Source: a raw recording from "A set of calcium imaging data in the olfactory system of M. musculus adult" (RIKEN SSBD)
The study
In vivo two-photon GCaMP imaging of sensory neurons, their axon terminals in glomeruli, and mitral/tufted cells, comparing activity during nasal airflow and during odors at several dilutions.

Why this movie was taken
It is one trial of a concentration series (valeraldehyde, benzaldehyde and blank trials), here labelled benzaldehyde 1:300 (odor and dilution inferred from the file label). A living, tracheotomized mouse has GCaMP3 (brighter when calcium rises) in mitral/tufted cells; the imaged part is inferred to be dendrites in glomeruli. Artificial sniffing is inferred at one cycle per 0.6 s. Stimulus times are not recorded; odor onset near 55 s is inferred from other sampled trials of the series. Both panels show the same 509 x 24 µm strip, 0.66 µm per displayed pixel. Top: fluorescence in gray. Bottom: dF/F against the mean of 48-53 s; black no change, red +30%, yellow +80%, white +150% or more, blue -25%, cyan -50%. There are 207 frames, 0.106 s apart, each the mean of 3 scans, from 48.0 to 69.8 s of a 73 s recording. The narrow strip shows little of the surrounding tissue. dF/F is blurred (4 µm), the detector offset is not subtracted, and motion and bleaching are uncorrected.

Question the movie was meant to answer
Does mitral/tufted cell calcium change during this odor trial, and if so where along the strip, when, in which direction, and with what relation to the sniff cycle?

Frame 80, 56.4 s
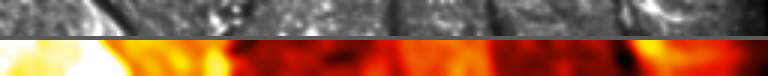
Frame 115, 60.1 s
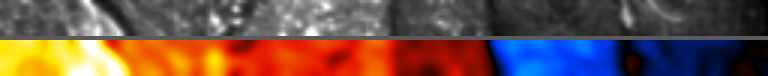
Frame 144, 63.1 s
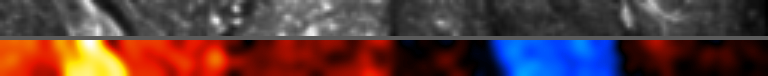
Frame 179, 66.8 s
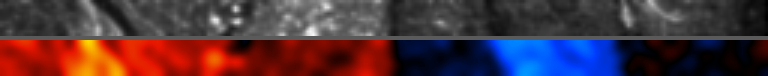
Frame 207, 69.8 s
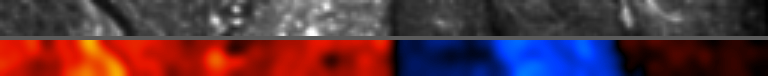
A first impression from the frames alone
A glomerular territory flips from excitation to long, rhythm-free suppression within about three sniffs. Seen: the unit peaks near 52-58% on the first odor sniff, near 22% on the next, crosses baseline at about 57.3 s, and stays 25-30% below it from about 59 s, past the probable odor end at 61.3-61.8 s. It loses its pre-odor 0.6 s swing, while its neighbours keep theirs. The decrement from sniff to sniff suggests a use-dependent process, such as receptor neuron adaptation or depolarization block, or a slow presynaptic brake on the terminals. Notes on other trials say the same unit is strongly excited at 1:8100, so a sensitive glomerulus may silence itself at high concentration. The mechanism is inference.

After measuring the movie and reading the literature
Strong odor switches off a glomerulus's raised activity
In one trial in one mouse, a strong benzaldehyde stimulus briefly excited one smell-processing unit and then removed its ongoing airflow-linked activity; the apparent suppression is mostly a return to about the quiet level the unit had before stimulation in two of four other trials, because it started this trial unusually active.

Two limits come first. No second trial at this dose could be opened, and the cause cannot be tested in output-side recordings alone.

In this one trial, the unit left of the oval landmark does flip. With benzaldehyde 1:300 its calcium rises by 58% on the first odor sniff and 22% on the next, is below baseline from 57.5 s, and sits 28-29% below it to 66 s. The 0.6 s swing falls more than tenfold. The tissue did not move and its fine texture is preserved.

The meaning of "below baseline" changes on checking. The unit's pre-odor level was quiet, with little rhythm, in two of four other movies: linearised gray 0.122 and 0.126. Before the 1:300 trial it was 0.235, with a strong rhythm; afterwards it was 0.132-0.138. Its ratio to the right-hand neighbour goes from 1.28 to 0.71, against 0.73 and 0.72 in the quiet trials. So most of the fall is loss of a raised, sniff-locked drive. One caution: if the movies were displayed at different gains, the final level would be 7-17% below the quiet levels, and some added inhibition is possible. The choice of the 48-53 s baseline for dF/F, not a projection, produced the apparent fall below rest.

Other measurements limit the claim. In the second trial that began raised, valeraldehyde 1:100, the unit fell only part of the way, so the switch-off is 1 of 2. Two other units do fall below their lowest pre-odor levels: B to 0.55x in the blank and 0.70x in valeraldehyde 1:100, C to 0.72x in valeraldehyde 1:8100. The blank case shows that flow or solvent can produce such a fall. The claim that neighbours keep their rhythm holds for B and C, not for the unit right of the oval.

At 1:8100 the same unit rises to the display ceiling and remains raised and rhythmic 14 s later, so dose matters or history does; one trial each cannot separate them. Carry-over from an earlier trial could explain the raised starts, but the order is unknown, and no pre-odor decay is seen.

Receptor-neuron adaptation or silencing and inhibition, including a brake on terminals, both remain open. The nearest paper opened, PMC8059884, already reports excitation followed by suppression, stronger adaptation and weaker sniff coupling at high concentration; PMC11908152 reports weaker output of sensitive glomeruli at high dose. What is left is one example of a trial-dependent raised state ended by strong odor. The likely source, Iwata et al. 2017, could not be read.

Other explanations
1. Receptor-neuron adaptation or depolarization block (0.4, untested): FOR sniff-to-sniff decrement, sensitivity at 1:8100, rhythm loss outlasting the odor. AGAINST no terminal signal; recovery barely starting by 70 s is long for simple adaptation.
2. Glomerular/interglomerular inhibition, including a presynaptic brake (0.35, untested): FOR published increase-then-decrease in sensitive glomeruli (PMC11908152), strongly active neighbours, possible 7-17% fall below quiet level, right neighbour also loses rhythm. AGAINST >8 s loss while B and C stay rhythmic; published M/T suppression usually accompanies less glutamate input (PMC8059884), which a presynaptic brake would also give.
3. Flow/solvent switching effect (0.08): FOR unit B falls to about half and loses much of its rhythm in the blank at 55-61 s. AGAINST U does not fall in the blank, and U's change outlasts the odor.
4. Receptor antagonism/inverse agonism (0.1): poor fit to initial excitation and to activation at 1:8100.
5. Focus shift or motion of this unit alone (0.03): shift <=0.1 px, texture preserved, oval constant.
6. Bleaching (<0.02): neighbours and blank show no matching loss.
Cause of the raised start: residual odor or after-activity (0.5): Bz 1:8100 leaves U raised and rhythmic at 70 s, and the next file number starts raised and rhythmic. AGAINST: trial order unknown, no pre-odor decay in Bz 1:300 (-0.1%/s) and a slight rise in Val 1:100 (+0.7%/s).

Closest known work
Nearest, opened: PMC8059884 (passages). Glutamate onto M/T tufts adapts across sniffs, more at the highest of three concentrations, with lower sniff coherence; excitation plus suppression in 3.5% of pairs (26/748); M/T suppression accompanied by less glutamate. Same: biphasic response, concentration dependence, loss of sniff coupling. Left as new: only a single-trial example in which the start level was raised compared with other trials and the fall ends near the quiet level, lasting >8 s.
PMC11908152 (preprint, passages): nearly half of M/T glomeruli rise then fall with concentration, linked to sensitivity and modelled by inhibition; amplitude across doses in awake mice, not within-trial loss of flow rhythm in the passages read.
PMC8474650 (passages): polarity change over repeated pulses in 18/500 output measurements.
PMC7198493 (passages): OMP-deficient receptor neurons burst then fall silent; knock-out only.
PMC5719977 (passages): history-dependent responses. PMC7378796 (passages): odor-free sniff locking. PMC4672005 (passages): M/T adaptation. PMC3610170 (passages): M/T dynamics and sniffing. PMC4585128 (not opened, abstract): habituation reflects reduced peripheral input.

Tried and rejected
Projection/averaging/excerpting: each frame averages 3 scans (0.106 s), about 5.7 frames per sniff, the same for all frames, so averaging cannot remove the rhythm in one unit at one time. The excerpt and the dF/F baseline (48-53 s) did create the impression of suppression below rest, because that window was raised; the excerpt also hides later recovery and earlier history. A 24 µm single-plane strip cannot exclude between-trial plane differences. Motion: none in this trial. The registration value of -129.7 px for Val 1:100 during odor is a failed match caused by the changed response pattern. Bleaching and clipping: rejected for U here; U at Bz 1:8100 hits the display ceiling, so its peak is a lower bound. Display gain: tested and not fully excluded. Positive control for the rhythm measure: unit B loses rhythm and regains it in the blank (0.053, 0.0235, 0.06). Generalisation to other units: failed, B (2 movies, one the blank) and C (1 movie) fall below their lowest pre-odor level. Opening trial 2 failed.

